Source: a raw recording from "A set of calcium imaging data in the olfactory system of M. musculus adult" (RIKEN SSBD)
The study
In vivo two-photon GCaMP imaging in adult mice of sensory neurons, their axon terminals in olfactory bulb glomeruli, and mitral/tufted cells. It compares activity during nasal airflow (natural breathing, artificial sniffing or continuous flow) and during odors at several dilutions.

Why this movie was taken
It is one trial of a series pairing benzaldehyde or valeraldehyde (1:100) with periodic or continuous airflow; this one is labelled benzaldehyde, periodic (one artificial sniff per 0.6 s). Odor, airflow and cell type (mitral/tufted, probably dendrites in glomeruli) are inferred from labels and signals. GCaMP (variant not recorded) brightens when calcium rises. Both panels show the same 509 x 24 µm strip, 0.66 µm per displayed pixel. Top: fluorescence, fixed contrast. Bottom: dF/F against the mean of 47-52 s, 4 µm blur: black no change, red +30%, yellow +80%, white +150% or more, blue -25%, cyan -50%. There are 207 frames, 0.106 s apart, each the mean of 3 scans, covering 47.0-68.8 s of a 76 s recording. Odor onset is not recorded; about 54 s is inferred from sampled trials of the series. Motion, bleaching and detector offset are uncorrected, so tissue movement can mimic signal changes.

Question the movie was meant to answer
Does calcium in different parts of the strip change with the sniff cycle or the odor, and if so where, when and in which direction?

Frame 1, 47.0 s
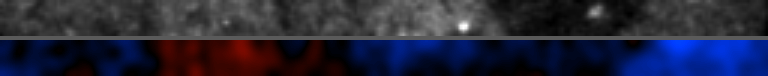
The strip probably crosses several olfactory bulb glomeruli, where sensory axons carrying the same odorant receptor release glutamate onto the dendritic tufts of mitral and tufted cells. Local periglomerular and short-axon cells shape that exchange, largely by inhibition. In other work, nasal airflow alone can drive these neurons, because sensory neurons respond to air pressure as well as odorants [PMC8007577], so each sniff can deliver a pulse of input even in clean air. Here an artificial sniff comes every 0.6 s, about six frames per cycle, and benzaldehyde is expected near 54 s. The test is whether odor strengthens, suppresses or re-times the airflow rhythm, glomerulus by glomerulus.

At this moment, before the inferred odor, the neuropil is already uneven. Grainy GCaMP-filled patches flank a dim gap that may be a vessel or weakly labelled tissue; the patches are roughly 75-95 µm across, close to the 78 µm median of adult mouse glomeruli [PMC12686850]. The small bright spots could be somata or processes. Calcium in the patch beyond the gap sits about 15-20% below its own 47-52 s mean, the brightest patch about 5% below, and a patch farther along about 8% above. Glomeruli at different phases of the sniff cycle would produce this, but one frame cannot separate phase from slow drift or tissue movement.

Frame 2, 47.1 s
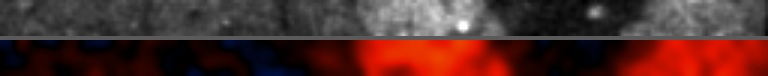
Two glomerular patches on either side of the dim gap fire almost together, probably because a sniff has just delivered a pulse of airflow-driven input. Within one 0.1 s frame, calcium in the brightest patch goes from slightly below its mean to about 30% above it, and the patch beyond the gap climbs from about 17% below to about 26% above. A jump this fast fits a synchronized burst in mitral/tufted dendrites, with calcium entering through voltage-gated channels and glutamate receptors. The grain and small spots hold their positions, and the two dimmer patches on the other side do not share the jump, so tissue movement or a global brightness change is an unlikely cause.

The patch farther along instead falls from about 8% above its mean to baseline. Since odor is not expected for another 7 s, airflow alone seems to split the strip into patches with different timing. That decline could be a different sniff phase or lateral inhibition; whether the pattern recurs every 0.6 s will test the sniff link.

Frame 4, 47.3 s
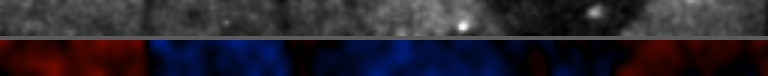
The burst in the two patches beside the dim gap is already ending, consistent with a brief sniff-locked input followed by calcium extrusion and buffering in the dendrites. Calcium in the brightest patch falls from about 30% above its mean to 15% above, then about 6% below, all within 0.2 s. The patch beyond the gap decays more slowly, through about 21% to 4% above, so the two rose together but do not recover together. Longer input, a slightly later input or weaker local inhibition could explain that lag.

On the other side of the brightest patch, two dimmer patches separate. The nearer one drops to about 6% below its mean while the farther one rises to about 8% above, with a sharp border along a thin dark seam. Such a border favours separate glomeruli with their own timing over tissue movement, and the spots stay in place. Because the reference averages over sniff cycles, a value below the mean may be only a trough, not active suppression.

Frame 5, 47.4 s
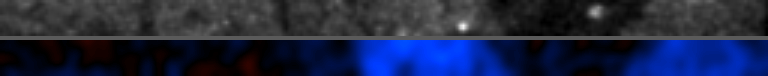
The two patches beside the dim gap are now heading into the trough of their cycle, with input probably lapsed between sniffs and the dendrites clearing calcium. Calcium in the brightest patch falls from about 6% to about 22% below its mean, and the patch beyond the gap drops from slightly above to about 15% below. That second fall is steep, so its slower decay looks more like a delayed end to its activity. Local inhibition could help cut both off, but the frames cannot show it.

This low comes about 0.3 s after their shared peak, half of a 0.6 s cycle, so a sniff-locked rhythm predicts a new rise near 47.7 s. Meanwhile, the two dimmer patches on the other side, which had opposite signs, both return to baseline. The bright spots stay in place and the four patches do not dim together, which argues against lateral shift or global dimming, though a small focus shift remains possible.

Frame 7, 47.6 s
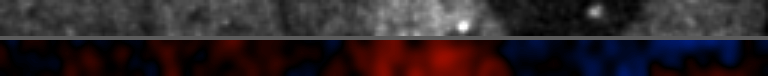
The next sniff-linked rise has begun in the brightest patch, probably as fresh airflow drives receptor input and calcium re-enters the mitral/tufted dendrites. Calcium there first sinks slightly further, to about 28% below its mean, then jumps to about 12% above within one 0.1 s frame. This comes about 0.5 s after the last peak and is still climbing, so it fits the 0.6 s cycle, though one repeat is not proof.

The patch beyond the gap also deepens, then climbs from about 26% below to near baseline, so it trails the brightest patch. That repeated lag suggests its later decay reflects slightly later timing rather than longer input.

Between the two dark seams, a dimmer patch rises first, to about 9% above its mean while the others are at their lowest, then falls as the brightest recovers. Its sharp borders and the stationary spots favour a separate glomerulus with earlier timing over tissue movement. Odor is not yet expected, so airflow alone could produce this sequence.

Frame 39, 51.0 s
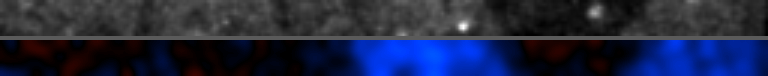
The airflow rhythm holds steady before odor, with each glomerular patch keeping its own place in the 0.6 s sniff cycle. The patch between the seams leads, reaching about 15% above its mean at 50.6 s. The brightest patch and the one beyond the gap peak at 50.7 s, near 33% and 25%. By 50.9 s the farthest patch is about 6% raised while the patch between the seams is about 7% below, the same opposition seen at 47.3 s. Both large patches are falling into their trough again at 51.0 s, matching 47.4 s. These states recur 3.6 s apart, exactly six sniffs, which strengthens sniff-locking.

Across the cycles, the patch between the seams peaks about 0.18 s before the brightest, the one beyond the gap about 0.04 s after it, and the farthest about 0.1-0.15 s after it. The first and last are therefore about half a cycle apart. Calcium rises from trough to peak in about 0.2 s and falls over about 0.3 s, fitting brief input followed by clearance. Different receptor sensitivity to airflow, or local inhibition, could set the order. Stationary spots and neighbours in opposite phase argue against tissue movement.

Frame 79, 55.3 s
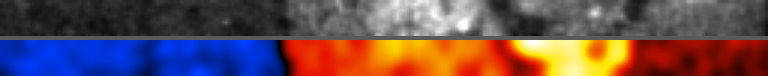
Benzaldehyde has very probably arrived, and the glomeruli split into a strongly driven group and a suppressed group. At 54.6 s the tissue still holds its pre-odor trough. The brightest patch then starts a rise of ordinary size. Within the next 0.1 s calcium leaps to about 70% above mean there and beyond the gap, and above 100% in a narrow patch beside the seam, whose airflow response had been weak.

The "gap" also exceeds 150% in places by 54.9 s, so it contains a dim glomerulus that is nearly silent in air, correcting my vessel idea; its low baseline and the display ceiling leave the true size uncertain. The spots stay in place, arguing against movement.

One sniff cycle later, the brightest patch remains near +53% where it had been about 22% below, while the patch beyond the gap has fallen to about +15%, so odor input outlasts the sniff unequally. The two patches on the seam's other side start to sink within about 0.1 s of the excitation and reach about 20% below mean, deeper than their earlier troughs. Lateral inhibition through periglomerular or short-axon cells is probable, but lost airflow drive could contribute.

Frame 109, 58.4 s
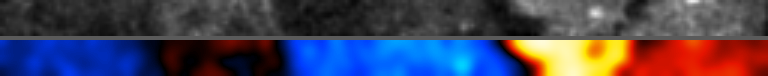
Benzaldehyde's early excitation has reversed in one set of glomeruli while persisting in another. The brightest patch slides below its mean by about 56.1 s. The narrow one beside the seam gives three more sniff pulses that shrink from about +95 to +53 to +13% before it too sinks near 56.9 s. Both now stay about 30-35% below their means for a whole sniff cycle, with almost no rhythm, so the "strongly driven group" did not stay one group. Their spots hold position while neighbours keep cycling, so sniffing continues and movement is unlikely.

This looks like lost sniff input plus possible inhibition: local interneurons could curb receptor-axon glutamate release and mitral/tufted dendrites. Receptor adaptation, or sustained depolarization blocking sensory firing, could also remove input; calcium cannot separate these. In other work, bulbar habituation after a 30 s odor was traced mainly to the sensory neurons [PMC4585128].

The dim-gap glomerulus now pulses with every sniff, from about +60% to above +130%, so its drive partly outlasts each pulse. Beyond it, calcium swings from about zero to +70-80%. Between the seams the rhythm is not weakened: it swings about 20%, from −18% to near its mean, and peaks about 0.2 s later than before odor, now in step with the excited glomeruli. Weak odor drive riding on suppression is a guess. The farthest patch stays 10-20% low.

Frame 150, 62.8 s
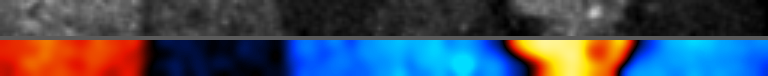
Benzaldehyde input very probably ends near 60.7 s, and the glomeruli switch state together within about half a sniff. The one beyond the dim gap is still pulsing, to about +60% at 60.5 s, then collapses through its mean to about 36% below by 61.3 s and stays there without rhythm. The dim-gap glomerulus stops its odor pulses and dips to about +45% at 61.0 s. It then recovers to a plateau near +95% with only a small ripple, about half a cycle away from its odor pulses.

The farthest patch reverses the other way. It rises from about 10% below its mean to +33% by 61.0 s and then cycles with every sniff, from near baseline to about +40%, four times its pre-odor swing. Those pulses show that sniffing continues, so the silence beyond the gap is an after-effect: airflow no longer drives this formerly strong responder. Adapted sensory neurons or inhibition could explain that.

The brightest patch and the narrow one had fallen silent much earlier and stay 30-40% low, so their silence, unlike that beyond the gap, began while odor pulses still arrived. Because their early silence did not free the farthest patch, lifted inhibition, my guess for its rebound, would have to come from glomeruli driven until 60.7 s; an off-response is another option. Between the seams, the swing shrinks to about 10% and returns to its early pre-odor timing. Opposite switches with spots in place argue against movement.

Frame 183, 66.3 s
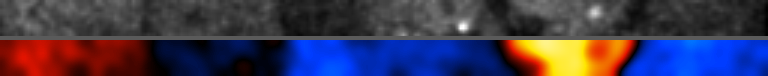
The brightest glomerulus has regained its sniff rhythm, so its odor-induced silence was reversible. From a flat level about 40% below its mean at 62.8 s, it shows a first small pulse at 63.6 s. Pulses then grow sniff by sniff, through about −10%, +16% and +29%, to +37% at 66.0 s, falling back to −15% by 66.3 s, close to its pre-odor swing. Its small spot, nearly lost at 62.8 s, brightens again in the same place, which favours restored calcium over movement.

Recovery is selective. The glomerulus beyond the gap and the narrow patch by the seam stay about 25-30% low, with at most a ripple of a few percent, and the dim-gap glomerulus remains near +90%. Sensory neurons leaving adaptation or depolarization block, at rates set by their receptors, could explain this gradual return; inhibition lifting locally is an alternative.

The farthest patch still reaches about +35% while its neighbours recover, so its large rhythm does not depend on the brightest glomerulus being silent. It now peaks about 0.2 s before the brightest, whereas before odor it rose about 0.1 s afterward. Measured against the 0.6 s cycle, the farthest patch and the one between the seams keep nearly their old timing. It is the brightest glomerulus that returns about half a cycle away from its own, so its restored input or its inhibition has been re-timed.

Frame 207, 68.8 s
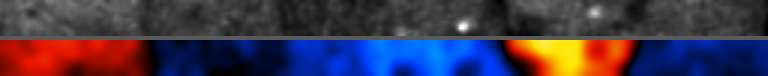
The glomerulus beyond the dim gap is beginning to cycle with the sniff again, alternating with the brightest glomerulus. Its ripple grows to a swing of about 20%: calcium is about 10% below its mean at 68.2 s, sinks to about 30% below at 68.5 s just as the brightest sits near +15-20%, then returns to about −7% by 68.7 s as that one falls to −20%. Before odor, the two peaked together. The glomerulus beyond the gap has come back at its own pre-odor place in the cycle, while the brightest keeps the half-cycle shift it returned with, so the brightest is the re-timed partner. Airflow-driven input recovering beyond the gap is likelier than added inhibition, and several successive cycles agree.

The brightest glomerulus still swings by nearly 60%; its lower last sampled peaks partly reflect only six samples per sniff. The farthest patch again peaks about 0.2 s ahead of it, reaching +25%, and its swing is slowly declining. The narrow patch creeps up from about −24 to −18%. The dim-gap glomerulus fades from about +88 to +70%, with a ripple of about 10% and no return of odor-sized pulses. Opposite changes with stationary spots argue against movement. Benzaldehyde therefore left glomerulus-specific changes in strength and timing that outlast its probable end by about 8 s.

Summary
Glomeruli in the strip read airflow and benzaldehyde through their own receptor inputs, probably shaped by local inhibition. Before odor (47.0-54.7 s), mitral/tufted dendrites, as inferred, gain calcium once per 0.6 s sniff, and each patch keeps its own phase. The brightest glomerulus and the one beyond the dim gap peak together, while the dim-gap glomerulus stays nearly flat.

Near 54.8 s the dim-gap glomerulus ignites and gives about ten sniff-locked pulses until 60.5 s. It dips at 61.0 s, then holds a slowly fading plateau (about +95 to +70%) with only a small ripple. Odor probably ended near 60.7 s, when several glomeruli switch within half a sniff.

The brightest glomerulus is excited at first, below its mean by 56.1 s, and cycling again from about 63.6 s, but half a cycle away from its old timing. The narrow patch beside the seam fades over four shrinking pulses and stays low. The glomerulus beyond the gap pulses until 60.5 s, then falls silent as an after-effect and slowly resumes at its old phase. The farthest patch is lowered during odor and from 60.9 s cycles about four times more strongly than before. Between the seams, odor lowers the mean but shifts the rhythm about 0.2 s later, and that shift reverses at the switch. Adaptation, depolarization block and inhibition remain unseparated.

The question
The movie largely answers it: where, when and in which direction are clear, and a second benzaldehyde trial repeats the sequence, but cause is not shown. Sniff-locked calcium appears in both large patches, earlier between the seams and later in the farthest patch. In a continuous-flow trial this pre-odor rhythm is absent, which ties it to pulsed airflow. Odor raises the dim-gap glomerulus and the one beyond it (54.8-60.7 s), excites and then silences the brightest and the narrow patch, and lowers the farthest two. Those two also fall at odor onset under continuous flow, when there is no airflow rhythm to lose, which favours odor-driven inhibition. Sharp borders, stationary spots and repeatability argue against movement as the main cause. The limits are inferred cell type and odor timing, possible focus change or bleaching, about six samples per sniff, an unsubtracted detector offset that compresses percentages, and a display that saturates at +150%.

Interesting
1. The dim-gap glomerulus gives large sniff pulses only from 54.8 to 60.5 s, then stays high. The plateau also follows benzaldehyde in continuous flow but is nearly absent after valeraldehyde, so it does not need airflow pulses. Lingering odor or recurrent dendritic excitation could sustain it. The switch is clear; its cause is uncertain. Record a valve signal and odor concentration, and image the axon terminals alongside the dendrites.

2. The two strongest airflow responders are silenced differently: the brightest during odor, the one beyond the gap only when odor probably ends. In both cases other glomeruli prove that sniffing continues. Sensory neurons sensitive to both stimuli may adapt or enter depolarization block, or their targets may receive more inhibition. I am confident in the sequence, not the mechanism. Vary concentration, image terminals, and block GABA receptors locally.

3. The brightest glomerulus returns about half a cycle (0.3 s) from its pre-odor phase, while the farthest patch and the one beyond the gap keep nearly theirs. The second benzaldehyde trial shows the same shift; with valeraldehyde, which does not silence it, the phase is unchanged. Odor history can therefore alter sniff-phase timing in one glomerulus. Confidence in the shift is fairly high, in its cause low. Use faster scanning and a logged sniff signal, with odorless controls and longer recordings to see whether the phase recovers.

